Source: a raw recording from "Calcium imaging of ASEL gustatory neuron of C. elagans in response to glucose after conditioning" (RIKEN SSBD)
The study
Adult worms expressing the FRET calcium indicator YC2.60 in the taste neuron ASEL were kept overnight on NaCl-free plates with 100 mM glucose (conditioned) or without (naive), then imaged in a microfluidic device while glucose at the nose was stepped. Groups are naive wild type, conditioned wild type and conditioned unc-13(e51), a synaptic transmission mutant.

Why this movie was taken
It is one of several recordings of the control group, naive wild type, for comparison with the conditioned groups. The same head is shown three times: CFP (left), YFP (middle), YFP/CFP ratio (right; blue 1.5 or less, red 3.7 or more; higher means more calcium; brightness follows total fluorescence). 241 frames, about 0.54 s apart, 0 to about 130 s; 0.4 µm per pixel. Glucose is 15 mM, then 0 mM from about frame 101 (54 s), then 15 mM again from about frame 201 (109 s); switch frames are inferred from the protocol. Smoothed and background-subtracted; no motion, bleaching or bleed-through correction. Colour at dim edges or in autofluorescent tissue is not a calcium readout; movement and focus also alter brightness.

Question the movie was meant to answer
Does the ASEL ratio in a naive worm change, or not, around the glucose steps, and if so when and where?

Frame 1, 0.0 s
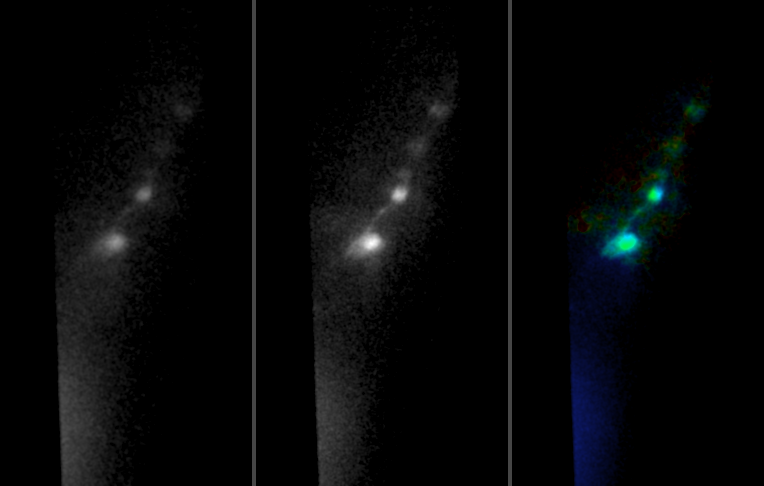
The system is ASEL, the left ASE taste neuron of *C. elegans*. Its dendrite reaches the nose tip, where the sensory cilium meets the outside world, and its axon signals to interneurons in the nerve ring. In salt sensing, other work shows that an up-step of NaCl excites ASEL through cGMP and TAX-2/TAX-4 channels, and calcium then enters through voltage-gated channels. Calcium binding to YC2.60 brings its CFP and YFP closer together, raising YFP/CFP. The experiment asks whether removing and then restoring glucose shifts this calcium in a worm without glucose conditioning.

Now, in 15 mM glucose, the neuron appears to be at a low-to-middle calcium level: the large body, probably the ASEL soma, has a ratio of roughly 2 to 2.6, well short of the top of the scale. A thin process links it to a smaller bright spot at a similar ratio, perhaps the axon seen where it turns in the nerve ring or a dendritic swelling. Fainter signal continues beyond, probably along the dendrite toward the nose. The low-ratio tissue behind the soma is likely autofluorescence, and the scattered high values around the cell are dim-edge noise. One frame cannot establish whether this baseline is steady.

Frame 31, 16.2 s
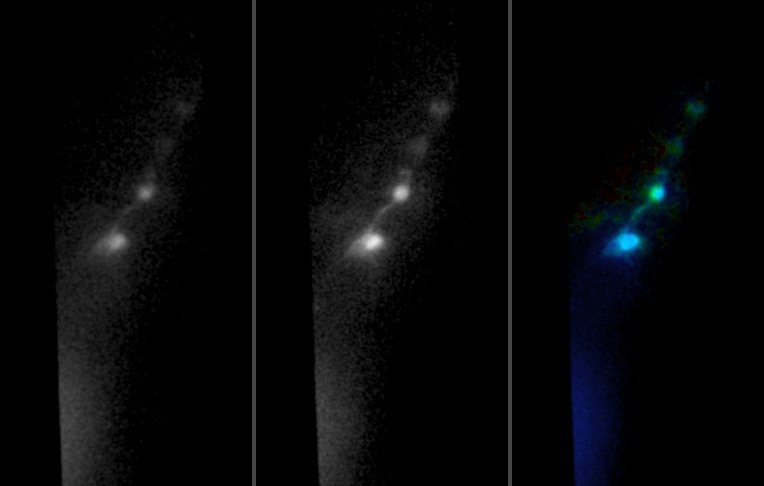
ASEL's soma drifts toward lower calcium while glucose stays at 15 mM, so this is a settling baseline and not a response to a glucose step. The soma ratio falls from about 2.3 to just below 2. Much of the drop comes in the first 5 s and the rest is slower, with a small rebound near 13.5 s that is close to the flicker. CFP brightens by about a tenth as YFP dims, as expected for less FRET. The bright spot on the process falls less, from about 2.35 to 2.1, and stays above the soma.

Calcium that was raised by handling, earlier flow or the onset of excitation light may be being cleared by pumps and exchangers, as voltage-gated entry subsides. Faster bleaching of YFP than CFP would also lower the ratio, and would brighten CFP too by releasing it from FRET. The smaller fall at the spot argues somewhat against uniform bleaching, although focus and background differ between the two sites. Any response to glucose removal must therefore stand out from this downward drift.

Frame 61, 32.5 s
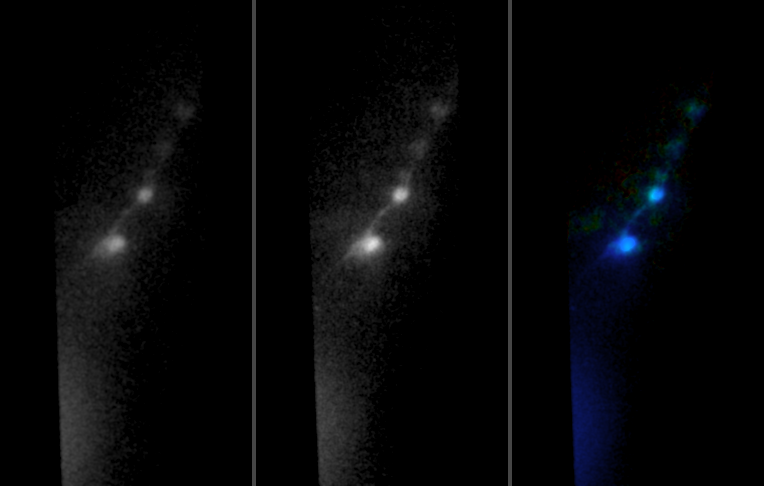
ASEL's baseline keeps sinking in unchanged 15 mM glucose, and the bright spot on the process now joins the decline. The soma ratio eases from about 2 to roughly 1.8, mostly by about 24 to 27 s, then nearly levels off. The spot falls from roughly 2.2 to 1.9 with more flicker, and the process between them drops too, so the soma and spot are now closer together. No transient rises above the flicker, so the neuron shows no sign of spontaneous activity here.

Clearance of calcium towards rest, with little new voltage-gated entry, would fit this slow, shared decline. So would YFP bleaching faster than CFP, and the spot's catch-up weakens my earlier argument against bleaching. The higher ratio on one side of the spot probably reflects slight channel misalignment and not a local calcium domain. With the soma approaching the bottom of the display range, a rise after glucose removal would be easier to see than a further fall.

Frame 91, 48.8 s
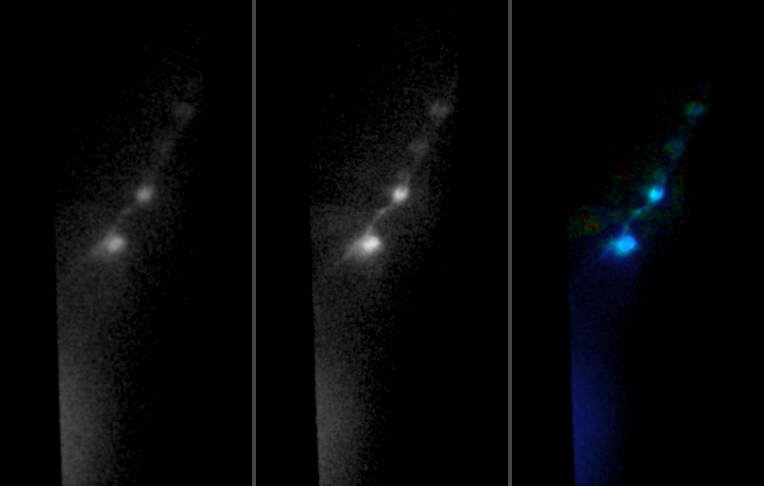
ASEL's decline stops and partly reverses while glucose is still at 15 mM, so this change comes before the inferred removal step and cannot be a response to it. The soma ratio bottoms near 1.75 at 35 to 37 s, climbs to about 1.9 by 40.6 s, eases to 1.8 by 46 s and ends near 1.85. The bright spot and the process between them rise alongside it to about 1.9 to 2, with no clear order between sites.

A small calcium rise, perhaps from a brief depolarisation opening voltage-gated channels along the cell, could do this. The CFP signal dims while YFP holds or brightens slightly, which fits more FRET. However, the dim haze around the soma also shifts upward at 40.6 s, so a focus or background change may contribute. YFP bleaching alone cannot explain a rise, so the earlier fall need not be purely bleaching either. The pre-step baseline therefore wanders by about 0.2, and a glucose response must exceed that.

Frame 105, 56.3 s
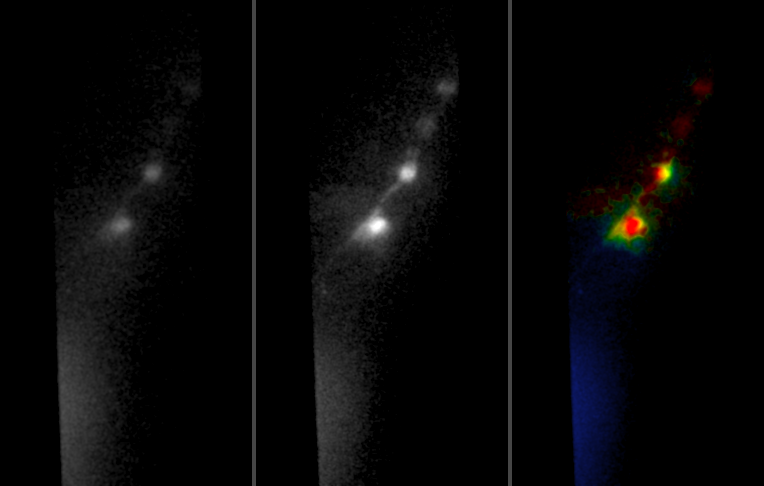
ASEL fires a strong calcium response that begins between 54.2 and 54.7 s, at the first time point after the inferred glucose removal. The soma ratio leaps from about 2.2 to 2.8, 3.3 at 55.2 s and the top of the scale, near 3.7, by 56.3 s, far beyond the earlier 0.2 wander. YFP brightens as CFP dims by about a third, as expected for increased FRET, and the head moves less than half a micrometre from 52.5 s to 56.3 s, so movement is an unlikely cause.

A smaller event comes first: the head advances about 8 µm at 51 to 52.5 s, and the soma then creeps from 1.9 to 2.2 with reciprocal CFP and YFP changes, so ASEL may have been mildly active before the switch.

The jump starts together in the soma, process and bright spot. The soma climbs about half a second ahead of the spot, which reaches only 3.3. The process seems fastest, perhaps because of its large surface-to-volume ratio, but its dim signal exaggerates the ratio.

Probably, removal depolarises the cell and opens voltage-gated calcium channels along it; in salt sensing, the L-type channel EGL-19 regenerates ASEL's depolarisation (PMC6401061). The sign is opposite to ASEL's known excitation by salt up-steps. Flow or osmotic change at the switch, or input from other neurons, remains possible.

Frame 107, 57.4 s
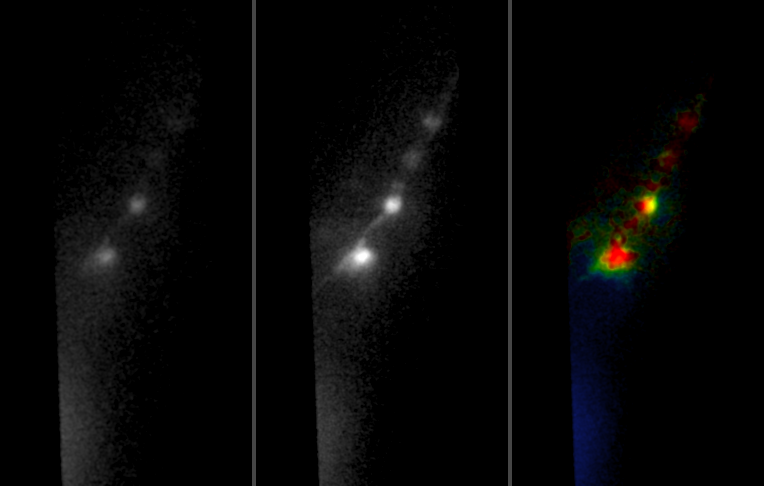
ASEL's calcium response has reached its peak or plateau about 3 s after the inferred glucose removal. The soma sits at the top of the ratio scale throughout, with no further clear rise after 56.9 s, when CFP is dimmest. The core is clipped by the display, so a small further rise there would be hidden. The bright spot holds near 3.3 with its usual side-to-side gradient, still below the soma, and the process between them stays high but noisy. Calcium entry is probably about matched by pumping and exchange, with no net clearance yet.

The head also pulls backward by about 14 µm in 1 s, faster in the second half, drawing more of the probable dendrite into view. This movement follows the calcium onset by about 2 s, so it cannot have caused the initial jump, though it could alter focus and the spread of high ratio now. The worm may be starting a withdrawal, but one coincidence cannot show that ASEL drives it.

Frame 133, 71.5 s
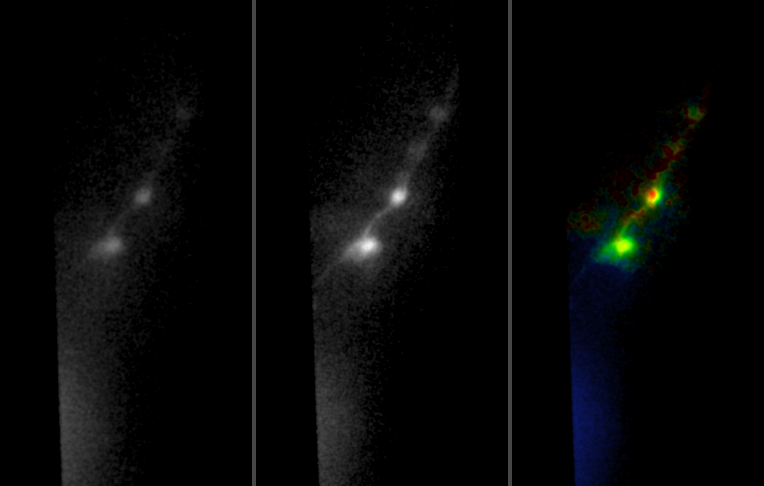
ASEL's calcium is falling from its peak while glucose, by the protocol, is still absent, so the response to removal is a transient that adapts. The soma is still near the top of the scale at 59.6 s, then declines to about 3.2 by 66 s and levels near 3.0 from 68 to 71.5 s, well above its pre-step level of about 2. YFP dims while CFP barely changes, as expected for falling FRET. The head pulls back until 58 s, advances again by 63 s, then slips back sharply around 69 to 70 s. The ratio does not follow these reversals, so motion is not driving it, and this was not a sustained withdrawal.

The bright spot lags: it climbs from 3.3 to about 3.6 at 58 s, stays there until about 65 s while the soma falls, and only then drops to roughly 3.2 to 3.4, leaving it above the soma.

Probably calcium entry is waning, through sensory adaptation or channel inactivation, while pumps and exchangers clear the excess. Longer entry or slower clearance at the spot could explain its lag, though background affects its ratio. YC2.60 binds calcium tightly, so the true fall may be faster.

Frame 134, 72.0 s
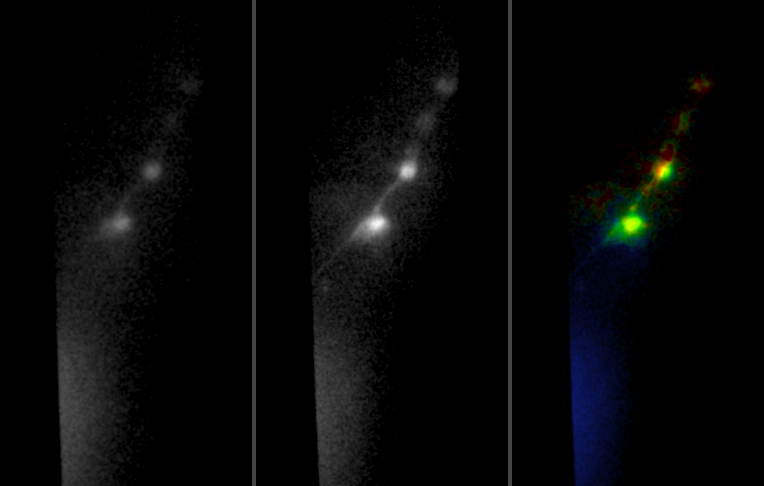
ASEL's calcium is unchanged over this half second. The soma ratio stays near 3.0, still well above the pre-step level of about 2, and the bright spot remains higher with a slightly weaker core, no more than its usual flicker. The neuron is partway through its recovery from the response to glucose removal, and has been on a brief level stretch since about 68 s.

What changes is the head: it moves noseward by about 9.5 µm, more than a soma's width, carrying the soma, the spot and the fainter points along the probable dendrite together. Body-wall or head muscles probably drive this brief advance. Because the soma's ratio survives such a quick shift, movement has little effect on its calcium reading, which supports treating the earlier fall as real. The patchier ratio along the thin process is less trustworthy, since its signal is dim and the two channels may be slightly misaligned. Nothing links this movement to a new ASEL signal.

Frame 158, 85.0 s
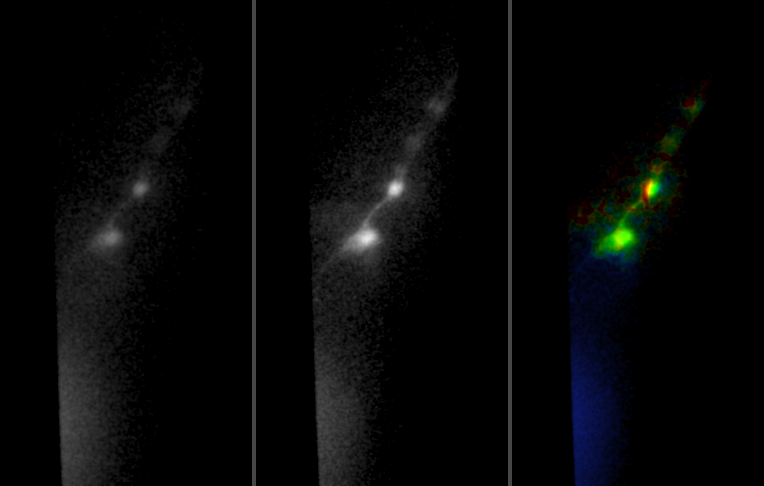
ASEL's recovery resumes while glucose, by the protocol, is still absent: calcium falls further but stays above its pre-removal level. The soma ratio holds near 3.0 until about 74 s, drops to 2.7 by 76.4 s, then sags slowly to about 2.5 by 83.4 s before turning up to about 2.8 at 84.5 to 85.0 s. The bright spot declines later and remains higher than the soma, easing from about 3.2 to 2.75 before it too turns up.

Probably pumps and exchangers are still clearing calcium while a small residual entry continues, so the transient has a long tail; slow calcium release from YC2.60 could lengthen it too. The final upturn spans soma, process and spot over three time points, with CFP dimming as YFP brightens, so it is probably a brief new entry. The head slips slightly backward from 84.5 s, so focus could add a little, but the turn begins just before that. It comes well before glucose is due to return.

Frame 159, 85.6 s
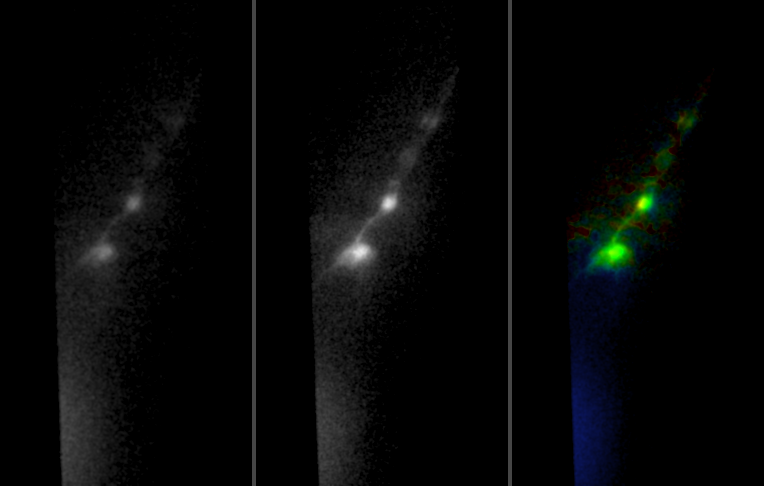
ASEL's calcium changes little over this half second, still partway through its recovery from the response to glucose removal. The soma eases from about 2.8 to 2.75, within its usual flicker, and remains above the pre-removal level of about 2. The slight upturn at 84.5 to 85.0 s therefore holds without building at this point.

The clearer change is that the head slips backward by about 6 µm, roughly one soma width, carrying the soma, bright spot and probable dendrite together; head or body-wall muscle probably drives this. The spot's strong side-to-side gradient shrinks at once, as its very high edge falls. A change tied so closely to movement fits shifting focus or channel alignment better than local calcium clearance. The spot's average barely changes, however, from about 3.0 to 2.9, so its modest lead over the soma in the recent recovery does not depend on that edge.

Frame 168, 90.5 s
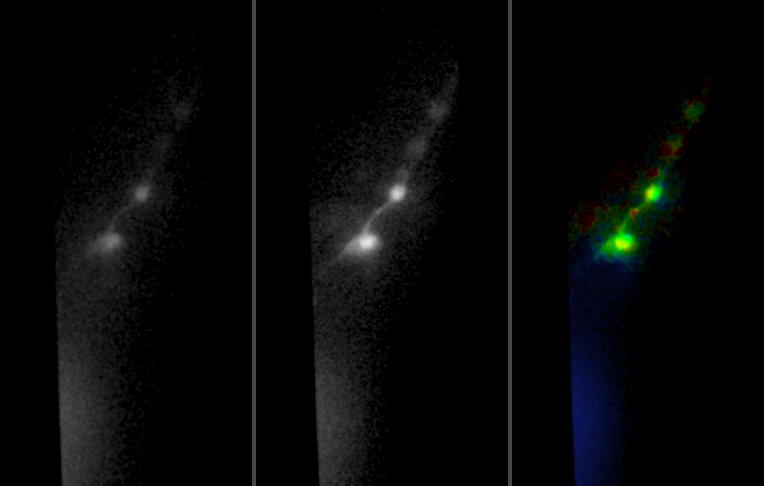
ASEL stays at a fluctuating, moderately raised calcium level while glucose, by the protocol, is still absent, so its recovery has all but stalled above the pre-removal level of about 2. The soma ratio hovers near 2.7 to 2.85, dips to about 2.6 at 88.8 s, then climbs at each time point to 2.9 by 90.5 s. This already slightly exceeds the upturn at 85 s, which did not build, but it is not yet clearly a new response.

Probably a small sustained or intermittent voltage-gated entry now nearly balances pumps and exchangers. Lasting disinhibition of the cell without glucose could maintain it, but this movie cannot test that.

The bright spot has fallen to the soma's level and ends slightly below it, so its late clearance has caught up, although its side-to-side gradient still comes and goes. Meanwhile the head wavers and creeps noseward by about 5 µm overall and the linking process bends more, so a focus contribution to the final soma rise remains possible.

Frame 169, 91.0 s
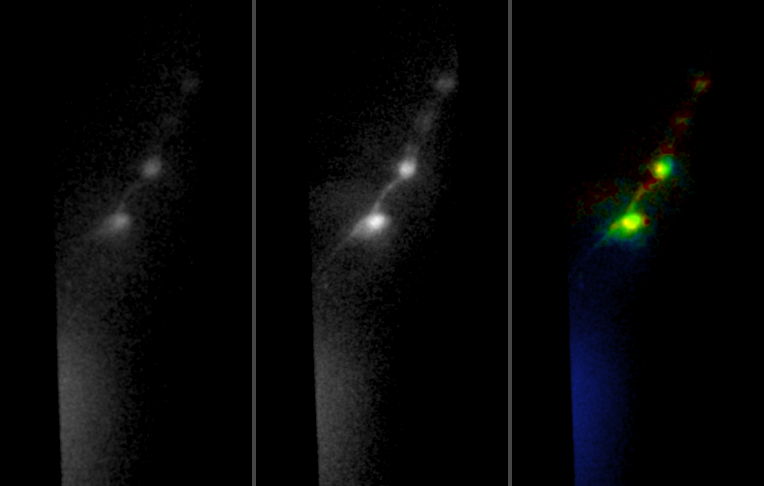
ASEL's calcium continues to creep upward over this half second, with glucose still absent by the protocol. The soma ratio goes from about 2.9 to 3.0, the fourth step up in a row since 88.8 s, and the bright spot rises from 2.8 to 3.0. Each step is within flicker, but together they suggest that residual calcium entry has begun to exceed clearance.

The worm's head advances noseward by about 9 µm, more than one soma width, carrying soma, bright spot and probable dendrite together. The spot moves about 1.4 µm farther than the soma, so the process between them lengthens and straightens a little, probably as head or body-wall muscles change the head's posture. A similar advance at 72 s left the soma ratio unchanged, so movement alone need not raise it.

The small, very high-ratio patch at the soma's edge arises with fast movement and fits channel misalignment better than local calcium entry. The soma core remains the more trustworthy readout.

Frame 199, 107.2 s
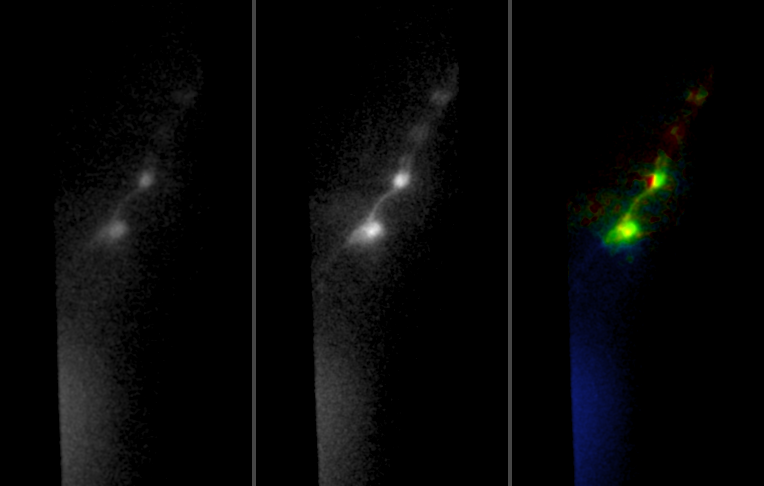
ASEL produces a second large calcium rise while glucose, by the protocol, is still absent, so no glucose step explains it. The soma ratio climbs from about 3.0 to 3.6 at 94.2 s, nearly the level of the first peak, eases to 3.2 by 97 s, is high again at 99.1 s (3.4) and 102 to 103.5 s (3.3), then steps down to about 2.95 at 104.5 s and holds there to 107.2 s. The bright spot follows, staying within about 0.2 of the soma for most of the rise.

The rise took about 5 s from its start near 89 s, against less than 2 s for the response to removal, so calcium entry was gentler. It spans the head's quick advance at 91 s, but most of the climb comes afterward with the head nearly still, and CFP dims as the ratio rises, so movement is an unlikely cause. Probably a renewed depolarisation reopened voltage-gated channels before clearance prevailed again, perhaps through intrinsic excitability or input from other neurons. ASEL now approaches glucose return on a steady shelf near 2.95, well above its pre-removal level of about 2.

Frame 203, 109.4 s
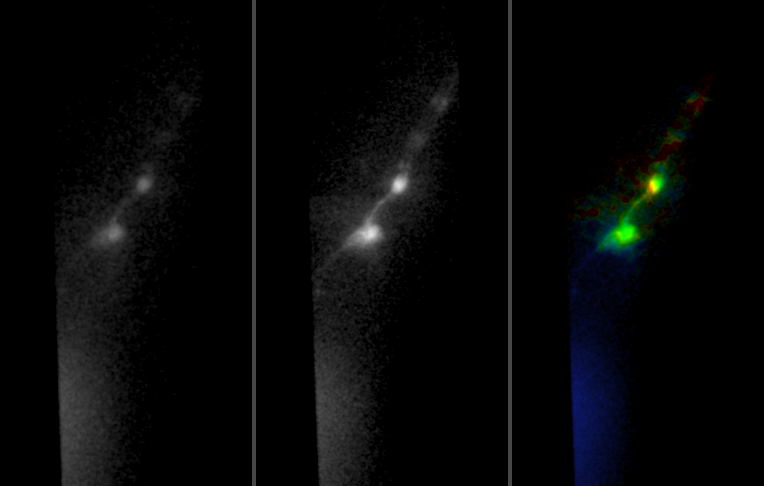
ASEL's calcium turns downward as glucose is due to return. The soma had held steady near 2.95 from 104.5 s and is still about 3.0 at 107.8 to 108.3 s; it then drops to 2.8 at 108.9 s and 2.7 at 109.4 s, the first two time points after the inferred switch. The delay of about half a second matches that of the rise after glucose removal. Restored glucose may therefore be closing off the drive that kept voltage-gated entry going, letting pumps and exchangers prevail.

Only two time points support this so far, and a drop of similar size occurred at about 104 s without any step, so chance or continued recovery from the second rise remains possible. The head slips about 3 µm backward around the switch and partly returns, but larger slips earlier did not lower the soma ratio. The bright spot stays near 3.0, again slower than the soma to follow. A real glucose effect should carry the soma on down, clearly below the 2.5 reached earlier without glucose.

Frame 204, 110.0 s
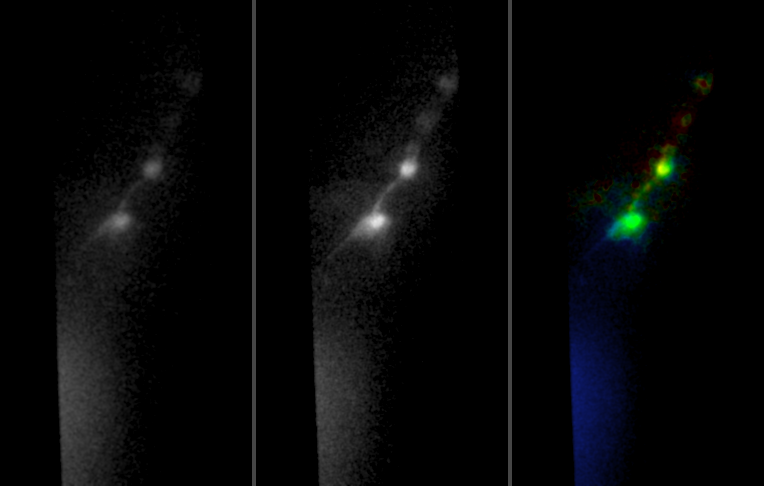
ASEL's calcium keeps falling in the first second or so after glucose is due to return. The soma ratio slips from about 2.7 to 2.6, already down from 3.0 just over 1.5 s earlier. Restoring glucose has therefore produced a prompt decline and not a jump like the one that began within a second of removal. Probably voltage-gated entry is shutting down while pumps and exchangers continue; this is still early, and the level is not yet below the lowest one reached without glucose.

The worm's head advances noseward by about 6 µm, roughly one soma width, with the bright spot and probable dendrite moving farther than the soma, so the linking process lengthens, probably through head-muscle activity. Both channels brighten with the movement, CFP more than YFP, so focus changes somewhat while the ratio still falls. Similar advances at 72 and 91 s did not lower the soma ratio, so this one is unlikely to explain the fall. The spot remains near 3.0 and its gradient shrinks with the movement, so its calcium lags behind the soma's.

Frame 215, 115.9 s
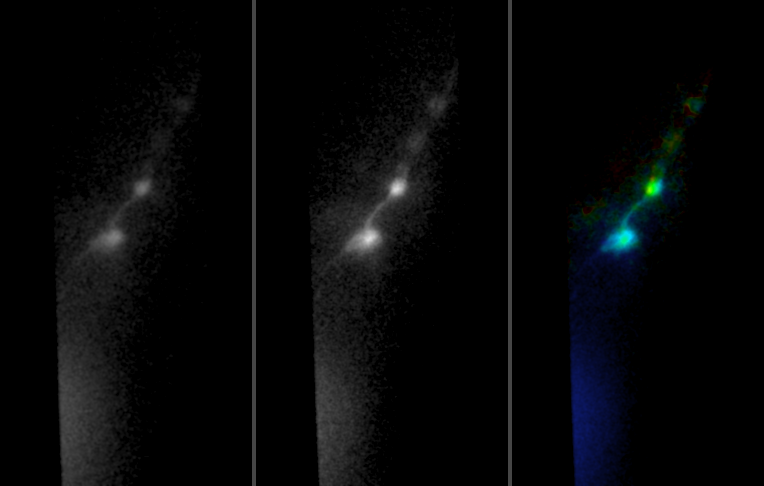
ASEL's calcium falls through the 6 s after glucose is due to return, and the cell nears its pre-removal level. The soma ratio goes from about 2.6 to 2.5 by 111 s, 2.35 by 113.8 s and 2.2 by 115.9 s, below the 2.5 to which it had recovered without glucose. The linking process falls with it, and the bright spot follows later and more weakly, from 3.0 to about 2.6. The head creeps back as the ratio falls and slips faster near the end, but earlier movements of this size left the soma's ratio unchanged.

Probably voltage-gated entry has subsided, letting pumps and exchangers prevail. The soma's fall since 108.3 s, about 0.8 in 7.6 s, is the largest over that span in the recording so far, although the decline at about 103 to 110 s is nearly as large because it overlaps it. Its start at the inferred switch, from a steady shelf, fits restored glucose removing the drive that kept ASEL active, the reverse of its excitation by removal. Continued decay of the second rise could still contribute. Restoration has evoked no excitatory calcium jump.

